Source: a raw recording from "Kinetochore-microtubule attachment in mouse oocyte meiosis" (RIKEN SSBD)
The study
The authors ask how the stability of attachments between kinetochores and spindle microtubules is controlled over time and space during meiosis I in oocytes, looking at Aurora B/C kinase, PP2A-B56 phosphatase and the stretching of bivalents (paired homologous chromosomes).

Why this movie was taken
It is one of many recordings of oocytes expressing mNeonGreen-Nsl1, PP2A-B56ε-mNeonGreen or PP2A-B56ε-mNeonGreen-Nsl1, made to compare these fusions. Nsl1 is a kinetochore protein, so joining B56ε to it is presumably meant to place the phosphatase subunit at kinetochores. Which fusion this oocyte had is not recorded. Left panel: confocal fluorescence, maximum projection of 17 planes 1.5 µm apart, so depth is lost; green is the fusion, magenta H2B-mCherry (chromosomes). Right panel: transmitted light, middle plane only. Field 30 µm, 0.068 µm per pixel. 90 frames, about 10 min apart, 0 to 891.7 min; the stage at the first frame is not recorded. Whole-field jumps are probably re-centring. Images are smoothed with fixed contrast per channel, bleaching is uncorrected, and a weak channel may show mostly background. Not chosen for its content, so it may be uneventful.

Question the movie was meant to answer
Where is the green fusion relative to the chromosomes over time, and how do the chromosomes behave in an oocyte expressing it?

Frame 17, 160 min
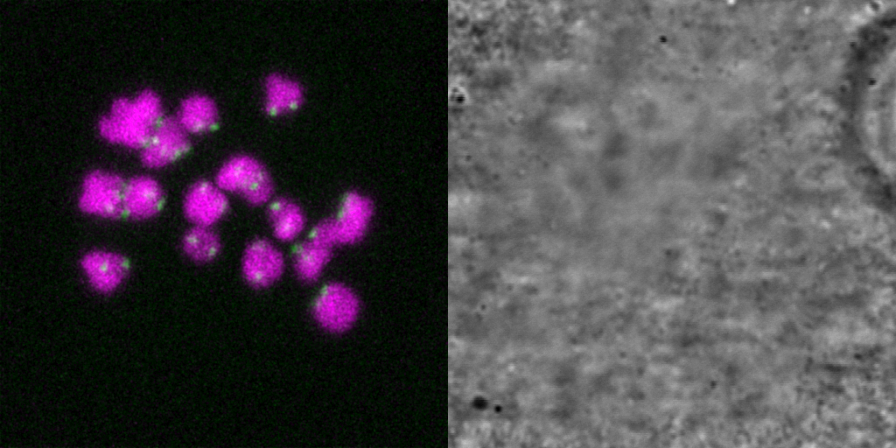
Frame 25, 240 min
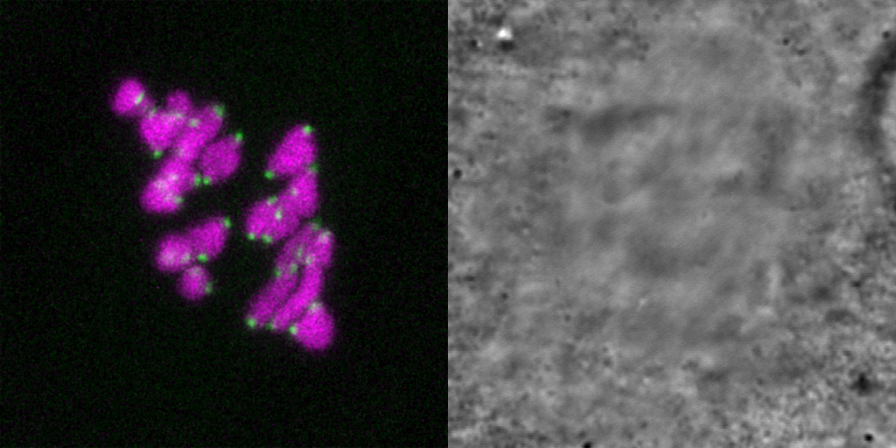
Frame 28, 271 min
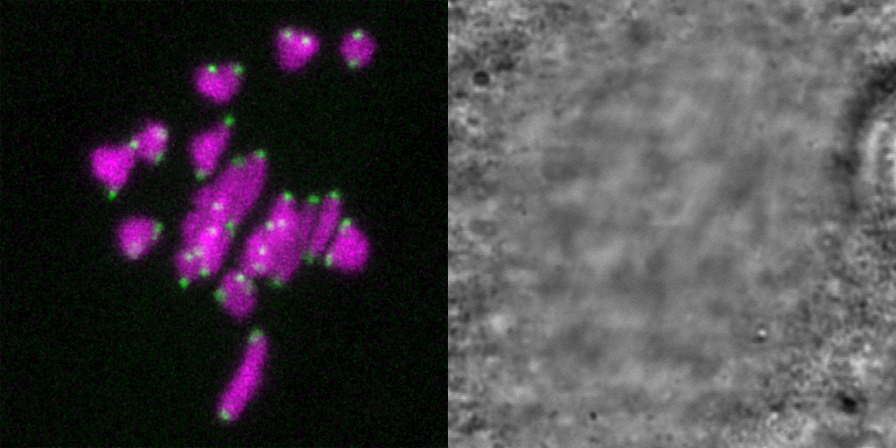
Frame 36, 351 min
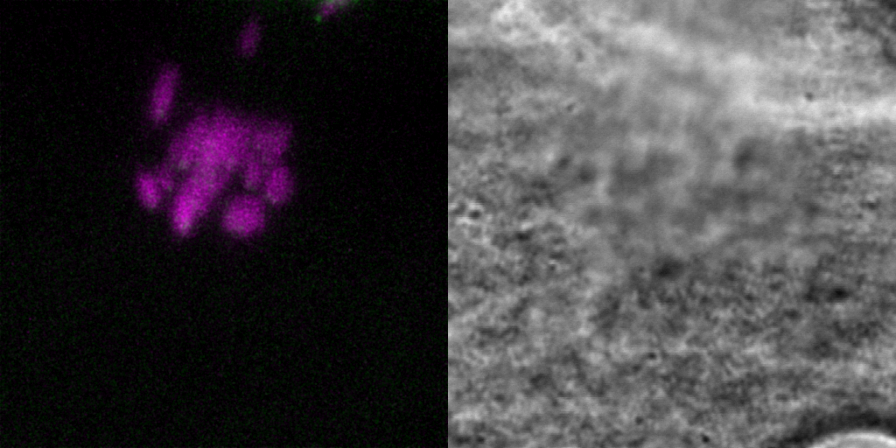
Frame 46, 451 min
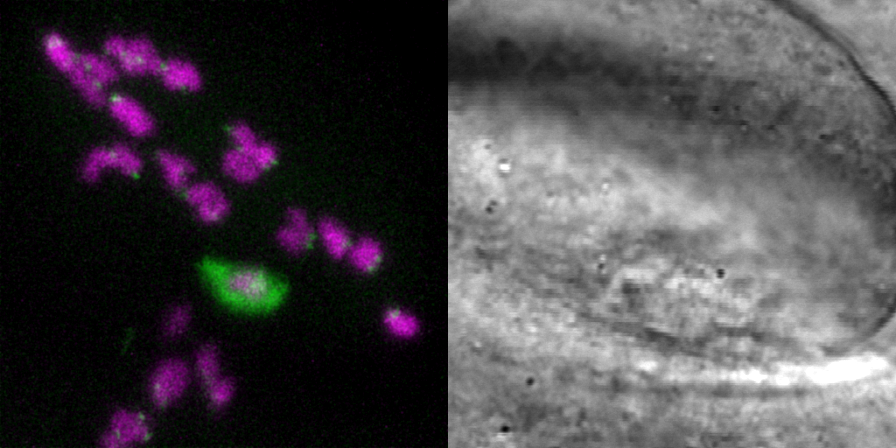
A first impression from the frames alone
Anaphase I starts although bivalents remain far from the plate, including one stretched off the equator. Seen: from 271 min one rod lies well outside the main group with fusion foci at opposite ends, nearly 6 µm apart. Other outliers carry foci on one side only. Several bivalents are still off the plate at 331 min, and by 341 min homologues appear to be separating. Known: the checkpoint monitors attachment rather than alignment, and PP2A-B56 opposes Aurora B/C at kinetochores. Inference: attachments may have become stable and checkpoint-silent before congression finished, so stretch and position were uncoupled. If the fusion carries B56ε this is the expected direction of effect, but mouse oocytes can also enter anaphase with a few misaligned bivalents.

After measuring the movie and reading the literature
Egg divides before all chromosomes line up
In 2 of 4 recorded mouse egg cells, including this one, paired chromosomes began to separate while some pairs were still far from the middle of the division machinery, a tolerance that is already known for mouse egg cells.

What cannot be tested comes first. There is no microtubule or checkpoint reporter, no z-stack, and no record of which fusion the oocyte carried. Cause and mechanism are therefore inferred.

The observation holds. From 271 min one long bivalent lies 9-11 µm along the spindle axis from the largest chromosome mass, with kinetochore foci at its two ends. The foci are 6.1, 5.5, 4.7, 4.4 and 5.2 µm apart in successive frames, and the bivalent bends at 301 min. It was thus stretched at times but not steadily. Other outliers first show both foci close together, later at opposite ends, and several rejoin the group. At 331 min at least three objects are still 9-13 µm out. By 341 min the chromatin is in pieces near half size and midzone material has appeared, so anaphase began in between.

Projection could exaggerate this. The full half-width across the axis is 7.6-10 µm, so distance alone excludes tilt only for the farthest outliers. A spindle tilted enough to explain the rest would be seen nearly end-on, which does not fit focus separations of 4-6 µm. The top edge clips some outliers, so counts are minimum values.

Anaphase with clearly off-plate bivalents is seen in 2 of 4 oocytes: this one and L7. L18 and L5 align first, although one L5 frame is missing. The isolated stretched rod is in 1 of 4.

The interpretation is only partly supported. It supposes stable, checkpoint-silent attachments before congression ended. Outliers with foci at both ends fit that. In each of the two oocytes, however, one outlier has its foci together on one side: toward the near pole here, toward the plate in L7. These do not look bioriented, though foci overlapping in depth remain possible. Bipolar stretch of every bivalent was therefore probably not required for anaphase. The link to B56ε is untested: green intensity does not identify the fusion, and the two oocytes with outliers did not divide plainly early.

The phenomenon is in print. PMC8590096 states that the oocyte checkpoint can fail to prevent anaphase with several misaligned chromosomes; PMC5665484 and PMC3898714 agree. The source abstract already separates attachment stabilisation from stretching; the paper itself could not be opened. What is left is one rod in one oocyte. The original stacks and the fusion of each oocyte would decide whether it matters.

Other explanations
1. Tilted spindle in projection: unlikely (<5%). My first half-width (6-7 µm) was a 5-95% value; the full half-width across the axis is 7.6-10.0 µm in frames 28-34. The extreme outliers (11-14 µm) exceed it, but an object at 8.8 µm in frame 34 does not, so distance alone does not exclude tilt for every outlier. Putting a plate bivalent 9-11 µm out would need a near end-on spindle, and the 4-6 µm projected focus separations would then be impossibly long in 3D. The z-stack test cannot be run.
2. Kinetochore B56ε stabilised attachments prematurely: untested, about 15% as contributor. Fusion unrecorded; green does not identify it (foci strong in main, L7, L5; almost absent in L18). The two oocytes with outliers divided about 290 and 325 min after envelope breakdown, not plainly early, without a known control.
3. Expression or imaging damage: about 25% as contributor; no tubulin channel. Two large cells form and chromatin stays in the midbody.
4. Frame 34 already early anaphase: possible for the suddenly longer bivalents (5.5-5.7 µm); outliers in frames 28-33 precede it.

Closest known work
PMC8590096 (opened, passages), nearest: the mammalian oocyte checkpoint can fail to prevent anaphase with several misaligned chromosomes. Same phenomenon. It cites Lane et al. 2012 (not opened), whose title says APC timing is predicted by attachment but not by alignment or tension. Differs: no B56 fusion.
PMC5665484 (opened, passages): several misaligned bivalents have no impact on MI timing. Same.
PMC3898714 (opened, passages): MI unaffected by rare misaligned bivalents; weak response to a few. Same.
PMC7363986 and PMC5733479 (opened, passages): summarise Yoshida 2015. Background.
PMC12457643 (opened, passages): bivalent stretching by radial position, after Kif11 loss; anaphase delayed or blocked. Differs.
Left as new: at most one rod stretched off the equator, in one oocyte of unknown fusion.

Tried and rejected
Corrected on checking: the L7 focus gap is 0.78-0.89 µm, not up to 1.4; the half-width used against tilt was too small. Dropped: that the heart bivalent moved poleward, because it was not tracked within the 10-min interval. Artefacts rejected: identical repeated frames around onset, saturation, choice of axis. Not possible: fusion from green intensity; full outlier count (top edge clips some); dyad counts per daughter. Chromatin overlaps the green midbody in the sampled frames 37-69; in projection, and not traced to an off-plate bivalent.

